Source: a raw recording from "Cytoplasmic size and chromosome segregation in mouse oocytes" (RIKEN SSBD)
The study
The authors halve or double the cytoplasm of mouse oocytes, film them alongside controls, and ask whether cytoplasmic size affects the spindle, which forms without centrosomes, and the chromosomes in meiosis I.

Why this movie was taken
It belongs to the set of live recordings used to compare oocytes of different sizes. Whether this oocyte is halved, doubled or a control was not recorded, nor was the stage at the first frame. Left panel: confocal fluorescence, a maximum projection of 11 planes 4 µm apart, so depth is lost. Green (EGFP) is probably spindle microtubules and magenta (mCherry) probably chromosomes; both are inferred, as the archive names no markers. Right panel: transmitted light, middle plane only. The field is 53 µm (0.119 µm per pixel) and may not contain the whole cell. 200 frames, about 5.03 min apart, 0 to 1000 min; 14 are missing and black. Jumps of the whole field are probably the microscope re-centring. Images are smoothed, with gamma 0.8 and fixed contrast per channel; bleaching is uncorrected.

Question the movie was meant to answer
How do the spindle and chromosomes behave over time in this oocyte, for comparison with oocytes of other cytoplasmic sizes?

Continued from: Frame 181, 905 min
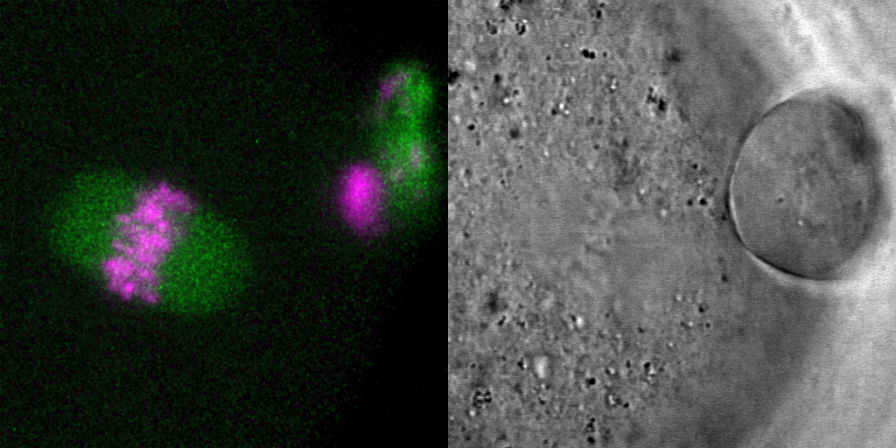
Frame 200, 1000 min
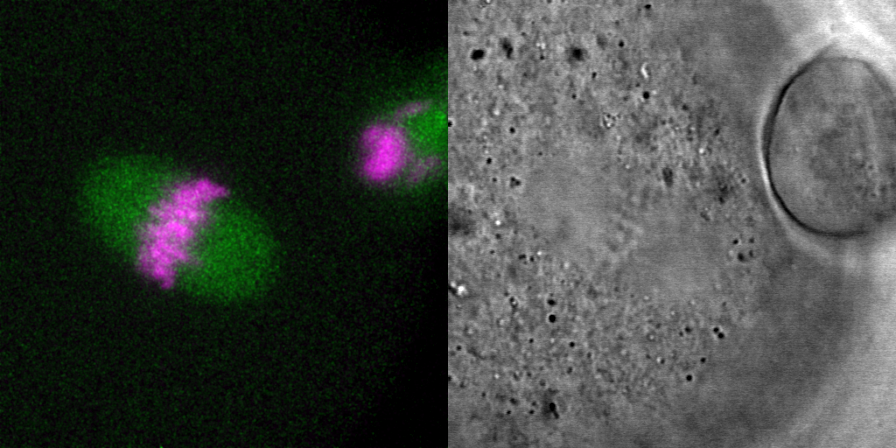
The oocyte ends the recording still holding metaphase II, about 410 min after its second spindle became barrel-shaped. Such a long hold strongly supports arrest, probably with Emi2 restraining APC/C until fertilisation, though neither is measured here. The spindle remains bipolar and near 25 µm long, with its chromosomes in an equatorial band about 6 µm thick. Small projections at the band's edge persist, but no sister chromatid sets move poleward. The spindle turned by roughly 20° between 940 and 955 min, stayed near that orientation until about 985 min and then swung about halfway back. The plate kept within about 23 to 27 µm of the polar body's main chromatin clump without a lasting trend, so this looks like rocking rather than migration.

The polar body's clump became rounder, while its microtubules tapered into a narrow extension carrying faint chromatin. It still reached beyond the in-focus outline at 980 min, favouring a persistent out-of-plane lobe. Its outer end is now outside the field, leaving fragmentation unresolved.

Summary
A mouse oocyte segregates chromosomes on a spindle built without centrosomes, then divides very unequally to keep its cytoplasm. This one began in prophase I, with an intact nucleus and chromatin around the nucleolus. The nuclear outline was gone by 25 min. Probable microtubules were clear among the chromosomes by 45 min and formed an elongated, apparently bipolar spindle of 38 to 40 µm from 85 min. Bivalents congressed mainly between 146 and 191 min while the spindle shortened to about 31 µm, and the last stragglers had joined by 337 min. The plate held to 447 min; by 457 min homologues lay in two sets about 20 µm apart and a furrow had already reached the midzone, probably after APC/C and separase acted. The furrow first left two cortical lobes; one was refilled with cytoplasm by 477 min and the other became the polar body. Without visibly re-forming a nucleus, the oocyte gathered its chromosomes on a second bipolar spindle by 578 min and had a plate by 613 min. Sister chromatids remained together until 1000 min, strongly supporting metaphase II arrest, probably maintained by Emi2.

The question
The movie answers partly. It describes this oocyte's behaviour clearly: an early elongated spindle (85–126 min), gradual congression with stragglers (146–337 min), a plate held to 447 min, two compact sets about 30 µm apart with no visible laggards (467 min), and a sustained second metaphase (613–1000 min). Its spindle was about 30 µm long in metaphase I and 23–25 µm in metaphase II. It cannot show a cytoplasmic size effect, because the oocyte's size class is unrecorded and no matched comparison is present. The early cortical arc fits a circle of about 66–69 µm, but that is a minimum if the plane misses the equator. Projection and tilt limit judgement of spindle length, brief misalignment (271–291 min) and segregation accuracy; chromosomes were not counted and attachments were not visible.

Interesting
1. Late asymmetry: at 457–467 min the spindle lay nearly parallel to the cortex with a lobe around each chromosome set, yet only one lobe was extruded. In other work, migration and protrusion after anaphase onset can rescue asymmetry when spindles lie non-perpendicular to the cortex (PMC6168559). Another oocyte from the same day also furrowed between two lobes. I am confident of the lobe change, less so of the cause. Test with full-volume imaging of actin and myosin, inhibiting each locally at anaphase.

2. Different spindles in one oocyte: the second spindle was shorter and its chromosomes went from scattered (568 min) to gathered at its middle within about 10 min, against several hours in meiosis I. Other work finds faster bipolarisation in meiosis II, where the cytoplasm holds more Prc1 and other factors (PMC7253481); that may matter more than the small cytoplasm loss. I am fairly sure of the difference, not the cause. Test by removing polar-body-sized cytoplasm before meiosis I, and by altering Prc1.

3. Divergent sister fates: polar body chromatin formed a compact bar at 568–578 min, loosened without settling into a clear plate, and mostly compacted by 889 min beside persisting microtubules. Limited cytoplasm or degeneration could explain this. I am sure of compaction in projection, though overlap contributes. Test with caspase and cyclin B reporters, and by enlarging polar bodies.

